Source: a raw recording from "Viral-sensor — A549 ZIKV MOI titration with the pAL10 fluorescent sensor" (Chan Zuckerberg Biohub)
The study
Live A549 human lung adenocarcinoma cells carrying a fluorescent Zika-virus sensor were imaged in 3D over time on a Dragonfly confocal: one uninfected control well and wells given Zika virus at MOI 0.2, 1 or 5, with 16 fields per condition. It is part of a wider viral-sensor timelapse effort.

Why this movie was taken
It is one field of the uninfected control (well 03), for comparison with infected wells. Left: fluorescence, white = pAL10 sensor (GFP readout). Right: label-free phase of the same field, one plane. From general knowledge, not the record, such sensors are anchored in the endoplasmic reticulum and move into the nucleus when cut by the viral protease. 100 frames, 30 min apart, 0 to 49.5 h after the first frame; time since infection is not recorded. 0.412 µm per pixel. Fluorescence is a projection that may not span the whole cell depth, shown reduced in size, with gamma 0.7 and fixed contrast; bright parts can saturate. Bleaching, drift and focus are uncorrected. Fields of one well may overlap. The recording was not chosen for any event.

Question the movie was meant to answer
Without virus, how do the sensor's location and brightness, and the cells' number, shape and behaviour, change or stay the same over about two days?

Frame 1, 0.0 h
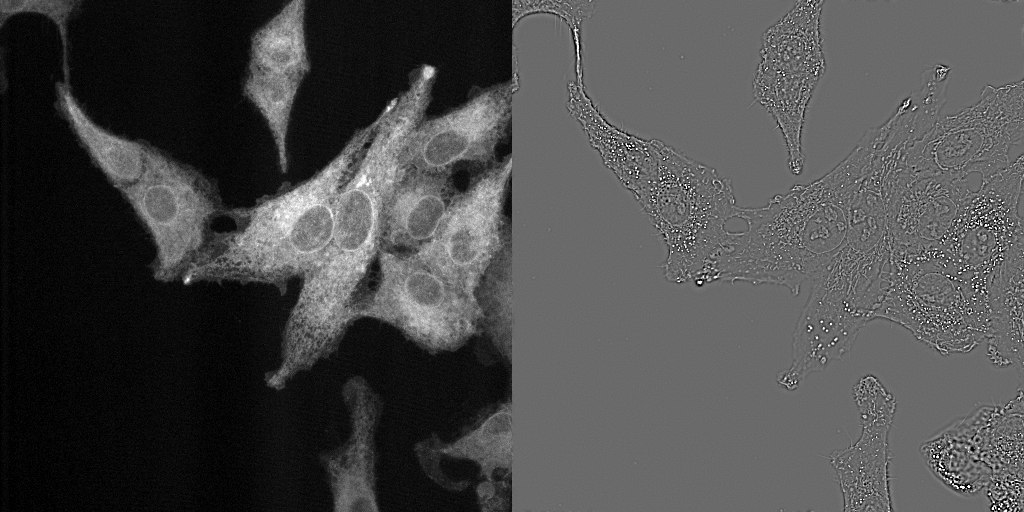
These A549 cells, a lung adenocarcinoma line of epithelial origin, carry the GFP-based pAL10 sensor. Sensors of this type are generally tethered to the endoplasmic reticulum (ER); when the Zika protease, working at the ER membrane, cuts the tether, the fluorescent part moves into the nucleus. This well has no virus, so it tests whether the sensor stays put while cells grow, crawl and divide for two days, and how much its location and brightness vary without a protease to cut it.

At the start the sensor looks intact. It fills a fine, mesh-like cytoplasm and outlines each nucleus with a thin rim, as expected for ER continuous with the nuclear envelope, while nuclear interiors are dimmer. The remaining nuclear signal could be out-of-focus ER above and below or a little free sensor. Cells differ in brightness, probably through unequal expression. Small bright patches beside one nucleus and at a few cell tips may be dense membrane or accumulated sensor.

About a dozen cells are attached and spread, some clustered and others spindle-shaped with tapering processes and open substrate around them, so there is room to migrate and proliferate. Phase shows nucleoli and refractile granules, probably lipid droplets or vesicles. No cell is clearly in mitosis.

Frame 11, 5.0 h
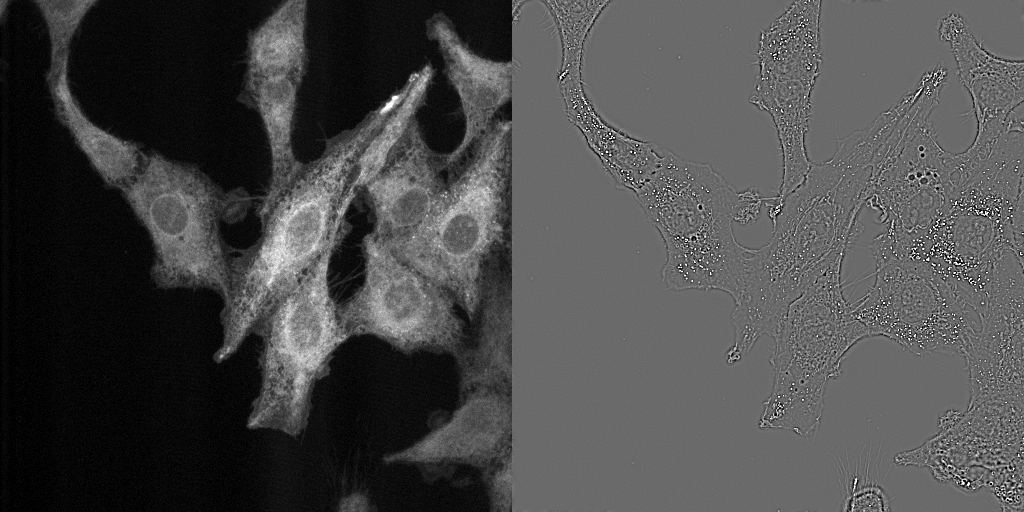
Without virus, the cells crawl and rearrange while the sensor stays at the ER: the mesh and nuclear rims persist, and no nucleus fills with signal. The left central cell narrows from a broad shape into a spindle. Its nucleus now looks brighter, probably because ER is gathered around and over it as the cell thickens, not because the sensor has been cut.

Its partner slides away, carrying its nucleus along its long axis, and by 5.0 h a gap has opened beside the neighbours, still crossed by thin strands. These, like the strands to the left-hand cell, are probably retraction fibres or stretched adhesions. The upper cell's tail meets the cluster by 1.0 h, so contacts form as well as break.

Bright patches persist at the narrowing tips, perhaps compacted membrane. Vacuole-like bodies that exclude the sensor appear in one right-hand cell from about 3.5 h. The lowest cell has pulled back and rounded, trailing fibres; this could be retraction or mitotic rounding.

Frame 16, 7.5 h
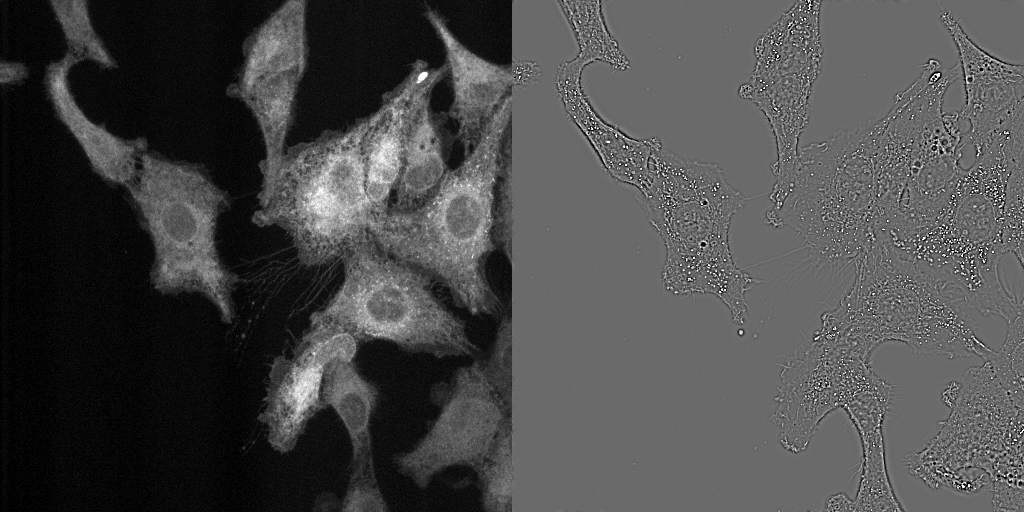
The first division in this field happens here, and the sensor stays with the ER through it. The lower partner cell draws in at 6.0 h on retraction fibres, its nuclear rim gone and dark gaps breaking up the sensor, probably where chromosomes or spindle exclude ER. By 6.5 h it is a small refractile ball joined by a narrow neck to a second body pressed against the bright spindle cell. The ball re-spreads downward by 7.5 h with a strongly bent nucleus. By then a second narrow, bright cell with its own small nucleus, absent before, lies beside the spindle cell where the mother's long upper arm had been. It is probably the sister, re-spreading along that arm; in other cells, retraction fibres keep a memory of the interphase shape [PMC7614879].

The bright spindle cell advances a thin sheet at 6.5 h, sheds its lower tail by 7.0 h and broadens, leaving beaded fibres on the substrate. The lowest cell re-extends toward the cluster as a single cell, favouring retraction over the mitotic rounding considered earlier. At upper left, a stretched cell contact breaks by 7.0 h.

Both new cells have bright nuclear regions, but rims are distinct; ER gathered around nuclei in compact young cells is likelier than cut sensor.

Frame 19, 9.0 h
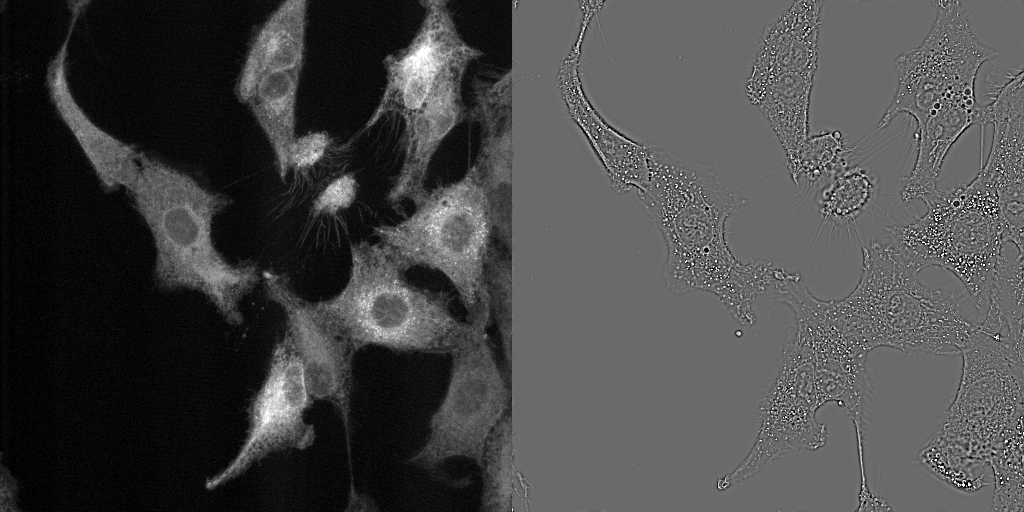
The bright, former spindle cell divides, the second division in this field. At 8.0 h it is still spread, with a rimmed nucleus and a broad thin sheet at its lower edge. By 8.5 h it has drawn in on long retraction fibres, the nuclear rim is gone and small dark gaps interrupt the sensor, probably where chromosomes or the spindle exclude ER. By 9.0 h two compact, similarly bright cells sit there, each still held by fibres that probably guide re-spreading. So nuclear envelope breakdown through separation took about an hour or less.

Both daughters inherit the sensor, as expected if ER is shared out at division. Their nuclei are not resolved, so brightness in such rounded cells should not be read as cleavage.

The lower daughter of the earlier division elongates, and its bent nucleus becomes oval with a sharp rim, showing the deformation was reversible. Its narrow probable sister, freed from the dividing cell, shifts upward with a clear nuclear rim, and the left-hand cell's tip reaches the lower group.

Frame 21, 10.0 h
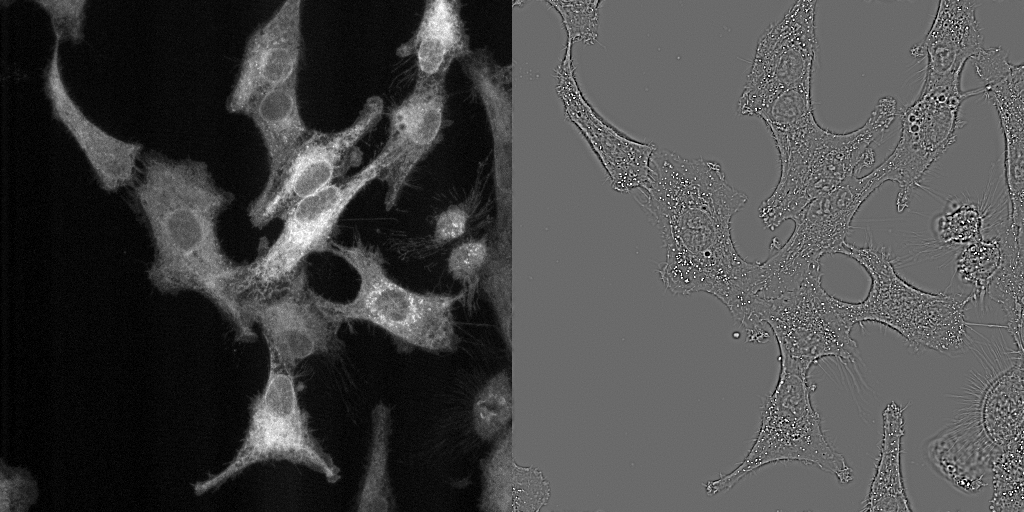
The uninfected cells keep cycling: the spindle cell's daughters return to interphase as a third cell divides. This pair re-spread by 9.5 h, probably re-using adhesions along their retraction fibres. By 10.0 h both have oval nuclei with sharp rims and dimmer interiors, so ER has re-enclosed the chromatin and the sensor is excluded again. This supports reading their earlier bright, rounded state as mitotic geometry rather than cleavage.

The right-hand neighbour with perinuclear puncta loses its nuclear rim by 9.5 h, with dark gaps where chromosomes or spindle probably exclude ER, and is two small cells on retraction fibres by 10.0 h. Both daughters carry puncta, so these sensor-rich bodies, perhaps ER aggregates or lysosomes, are shared out. The large lower-right cell rounds up on a fringe of fibres, with bright curved sensor beside a dark centre, probably in mitosis, though no division is visible yet.

The bright lowest cell spreads a broad, two-pronged front with its nucleus behind. The thin tail beside it retracts by 9.5 h.

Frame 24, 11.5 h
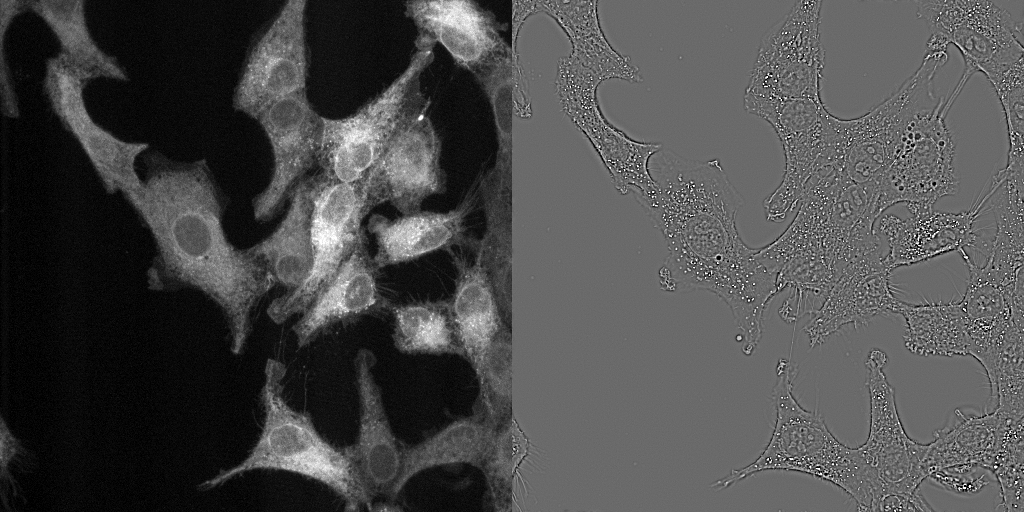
Without virus the cells keep dividing in close succession, and the sensor returns to the ER each time. The pair born by 10.0 h spreads into elongated cells with dim nuclei by 10.5 h. The other cell with perinuclear puncta, still interphase at 10.0 h, rounds on retraction fibres by 10.5 h, when puncta surround a dark centre probably occupied by chromosomes or spindle. By 11.0 h two separated daughters are re-spreading, and by 11.5 h nuclear outlines have returned. The large rounded lower-right cell is two cells by 10.5 h, partly hidden by the field edge.

The lowest cell stays tethered to the dim cell above at 10.5 h; by 11.0 h only a fine strand remains. The dim cell then retreats into the cluster, probably because tension is released, while the lower one joins a spindle neighbour.

The vacuolated cell compacts and its nuclear rim blurs, probably beneath overlying ER. The nucleus of the spindle cell's upper daughter looks double-outlined at 11.5 h, perhaps folded or overlapped.

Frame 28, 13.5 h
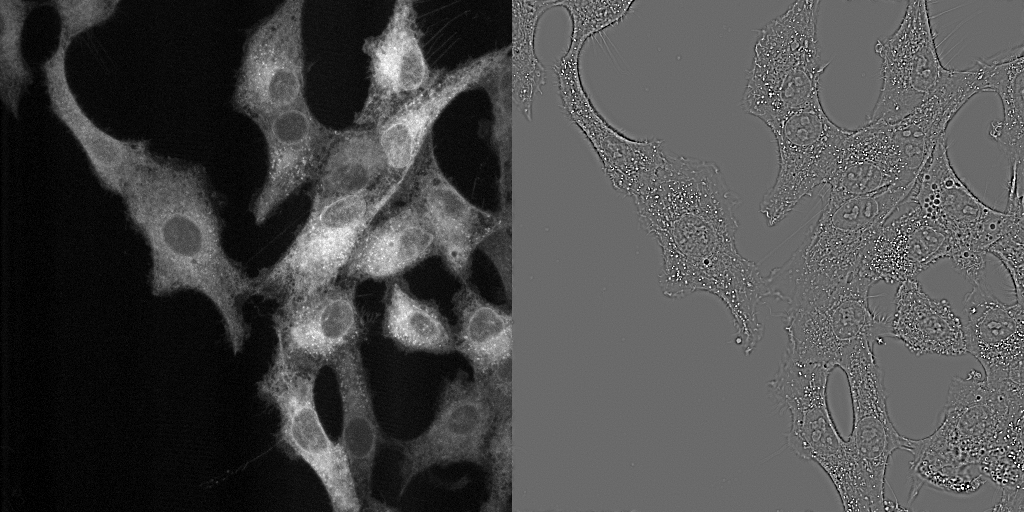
No cell rounds up or divides in these two hours; the cells instead spread, migrate and knit the cluster together, and the sensor stays at the ER. The spindle cell's daughters stretch in opposite directions, the upper one reaching the cells beside it by 12.5 h. The dim cell lets go of the large left-hand cell by 12.5 h, leaving fine strands, and its nucleus moves up to lie between them. The lower daughter then broadens and meets the left-hand cell by 13.5 h.

As the vacuolated cell re-spreads, its dim nucleus becomes distinct again, supporting overlying ER, not cleavage, as the cause of its earlier blur. The upper daughter's double nuclear outline persists as a lobed shape, then resolves into nearly one oval by 13.0 h, favouring a folded nucleus.

The lowest cell joins the cluster by 12.5 h and releases its side prong, leaving a beaded trail; with its spindle neighbour, it encloses an oval of bare substrate.

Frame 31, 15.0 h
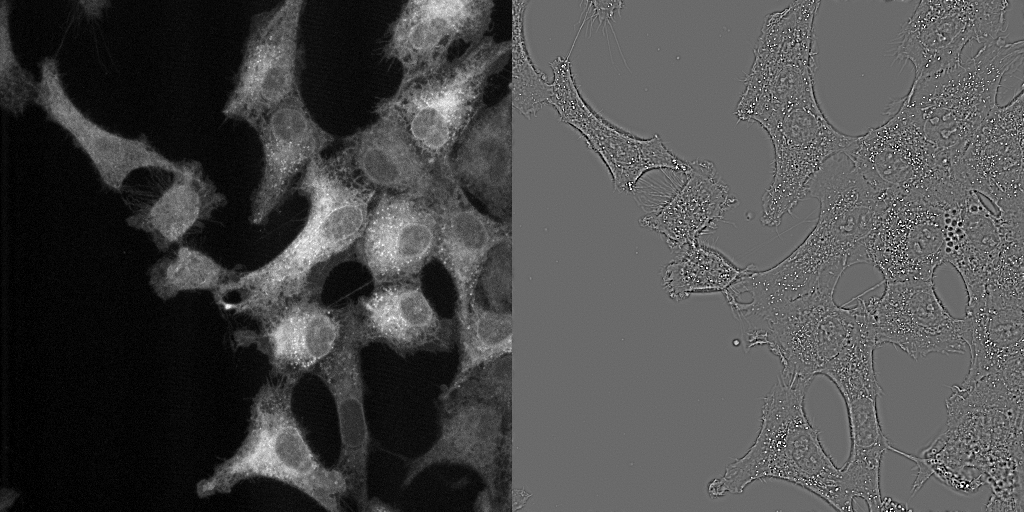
The large left-hand cell divides, ending the lull, and the uninfected cells again pass through mitosis without lasting sensor relocation. It is still spread, with a rimmed nucleus, at 14.0 h. By 14.5 h it has become a compact column on retraction fibres, its rim gone and a dark central gap probably marking condensed chromosomes. By 15.0 h two daughters are re-spreading with ruffled edges, still joined by a narrow connection. Their bright centres with blurred rims fit compact cells rebuilding ER and envelope, not cleavage. Rounding frees the neighbour above, which touches the upper daughter again by 15.0 h; the lower daughter stays joined to the cluster.

The spindle cell's upper daughter pulls in its long trailing process. Its nucleus becomes deeply cleft by 14.5 h, then nearly oval by 15.0 h, so the earlier resolution was temporary; folding under changing tension is likely. In the cluster, a widening gap is crossed by fibres, and the lowest cell broadens into a triangular shape with a new lower prong.

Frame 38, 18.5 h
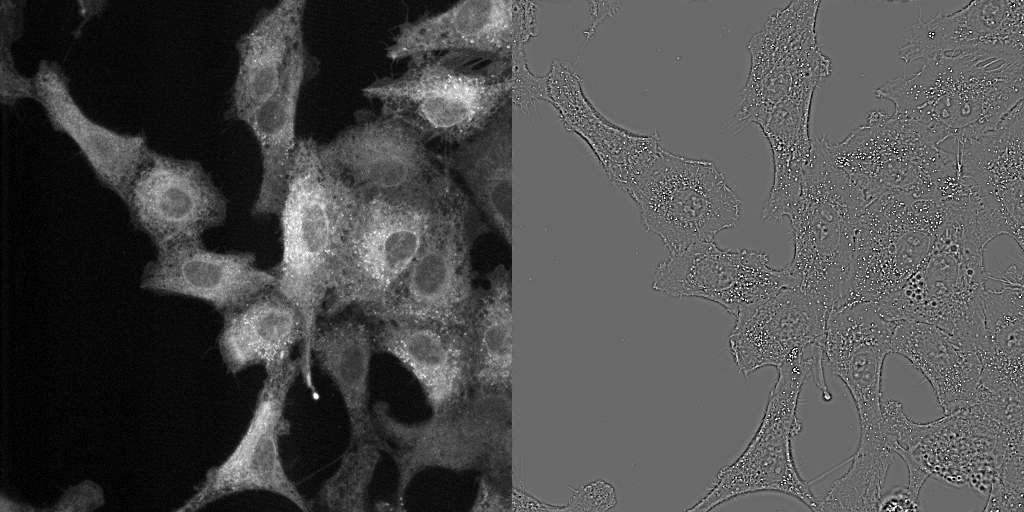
The new left-hand daughters complete their return to interphase, and uninfected cells nearby close gaps in the cluster. Both daughters spread by 16.0 h and then show dim nuclei with clear rims; this supports compact geometry and rebuilding ER, rather than sensor cleavage, as the cause of their earlier bright centres.

The bright central cell turns upright and spreads against its right-hand neighbours. The gap beside it widens at 16.0 h, then largely closes by 17.0 h and is covered by 17.5 h, probably as thin lamellae advance and make contact. At 18.0 h this cell shows a slender downward process, its bulbous tip farther out at 18.5 h, suggesting extension rather than a retracting tail, though its origin is unclear.

The lowest cell's link to the punctate cell thins, snaps by 17.5 h and is remade by 18.5 h, so contact loss is reversible. The dim spindle cell's nucleus shifts up by 16.0 h as its upper end broadens. No clear division occurs, and no nucleus fills persistently with sensor.

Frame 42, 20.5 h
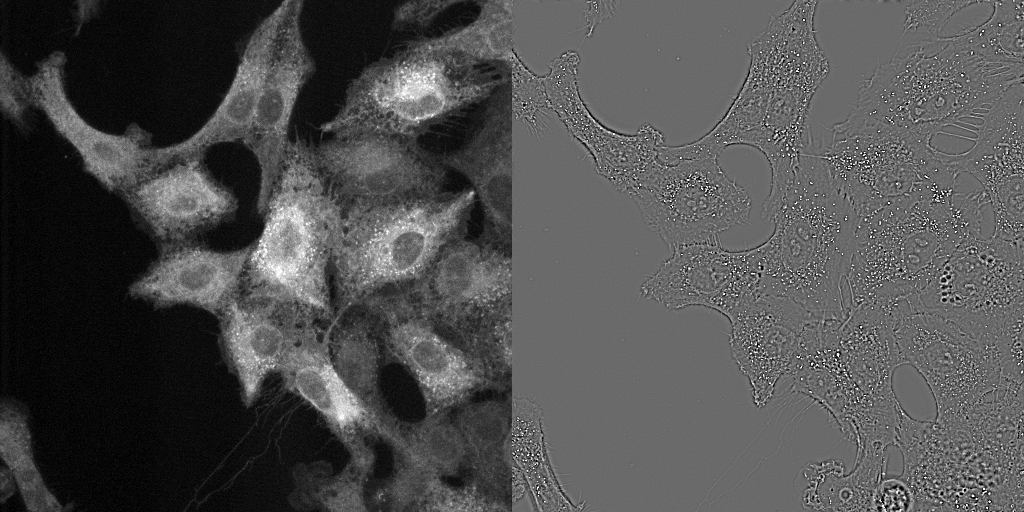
The uninfected cells remodel by pulling in protrusions and making new contacts, with no clear division and no lasting nuclear filling by the sensor. The lowest cell lets go of its far prongs, shrinks by 19.0 h and is packed against the punctate cell by 19.5 h, leaving long branched retraction fibres. It keeps its rimmed nucleus, so this is contraction of its adhesions rather than mitotic rounding. It then turns and elongates along the dim spindle cell.

The central cell's bulb-tipped process shortens by 19.0 h and is gone by 19.5 h, so the extension suggested earlier was brief or was a tail already withdrawing. That cell broadens, and by 20.5 h its nuclear rim blurs, probably under gathered ER, though early mitosis is possible.

One of the upper paired cells advances a process leftward from 19.0 h, touches the upper-left spindle cell by 20.0 h and thickens into a bridge, enclosing bare substrate. Between the central cell and its right-hand neighbour, a narrow gap reopens.

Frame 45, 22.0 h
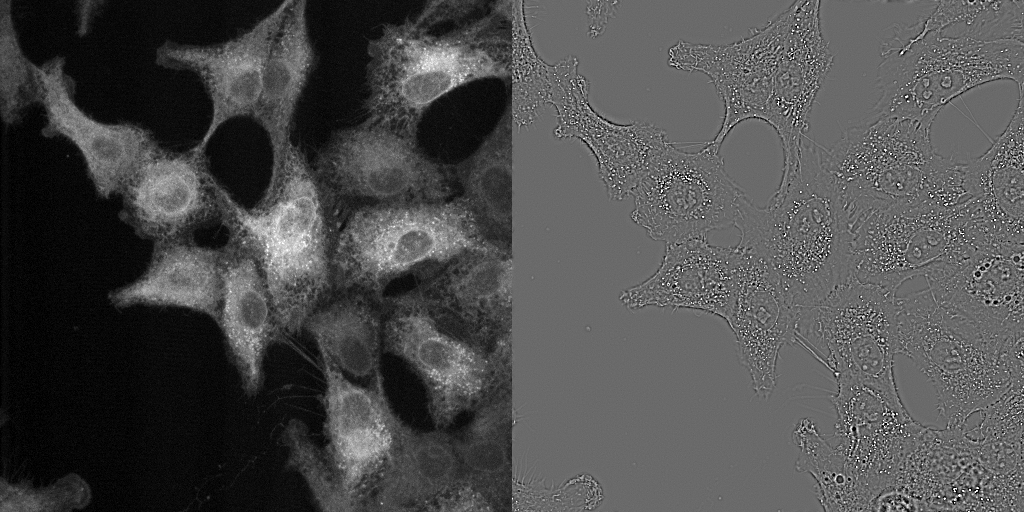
The uninfected cells trade contacts again, with no clear division and no nucleus filling with sensor. The lowest cell pulls away from the punctate cell: by 21.0 h fibres span their border, and by 22.0 h only a few long strands cross a broad gap. Its dense ER region leads and its nucleus trails, probably as its rear adhesions release under contraction. Its nuclear rim fades during this move, then returns by 22.0 h, fitting overlying ER or changing cell height.

The central cell shows a nuclear rim again from 21.0 h, so the early mitosis considered at 20.5 h did not follow. By 22.0 h its nucleus looks folded.

The upper paired cell's bridge thins by 21.5 h and is down to fine strands by 22.0 h, as that cell sends a new protrusion outward above it. The upper left-hand daughter reaches the central cell by 21.5 h, enclosing a small gap; its bright nuclear region keeps a rim. At upper right, a bare gap widens beside the bright cell.

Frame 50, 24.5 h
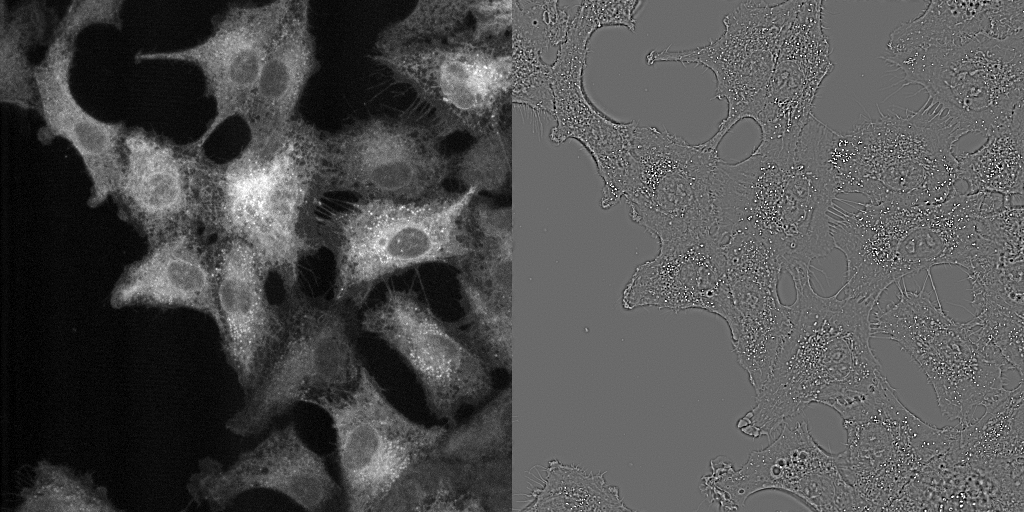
The uninfected cells redistribute across the substrate, closing some gaps and opening others, without a clear division in the field or nuclear filling by the sensor. The oval space above the central cell shrinks mainly from 22.5 to 23.5 h as surrounding cells advance thin margins into it, and the small gap between the left-hand daughters closes.

The central cell's dense ER gathers into a bright mass that obscures its nuclear rim by 23.0 h; a faint nucleus reappears beside the mass by 24.0 h. As the cell stays spread, shifting ER explains this better than mitosis or cleavage. Its punctate neighbour draws away, leaving parallel fibres across their border by 24.5 h while its own nucleus stays dim and sharply rimmed.

The dim spindle cell spreads a broad front into open substrate from 24.0 h, probably by actin-driven protrusion. Below, a dim cell with large vacuoles, probably swollen endolysosomes, moves into view, so vacuolation also occurs without virus. A cell rounds at the right edge at 24.0 h, but its fate is hidden.

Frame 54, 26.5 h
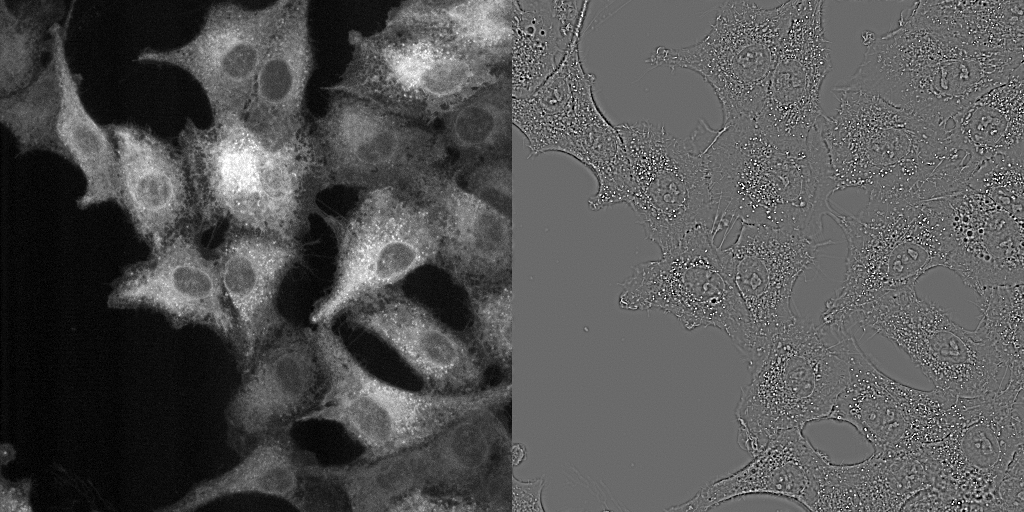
The uninfected cells keep trading contacts, with no clear division and no nucleus filling with sensor. The punctate cell loses its pointed right-hand tip by 25.0 h and broadens against its neighbours there. Its opposite end draws out into a thick tapering process by 26.0 h, probably a trailing tail still held by adhesions. A small rimmed body beside its sharply rimmed, dim nucleus may be a micronucleus or a vesicle wrapped in ER.

In the upper-right bright cell, dense ER shifts from one side of the nucleus to the other, probably as its microtubules reorganise. The central cell keeps such a mass beside a still-rimmed nucleus, so local brightness again reflects ER arrangement, not cleavage.

The gap above the central cell closes by 26.0 h after the thin arm bounding it is lost. Gaps open between the central cell and the left-hand daughters. The dim spindle cell withdraws its broad front from 26.0 h, so its advance was temporary.

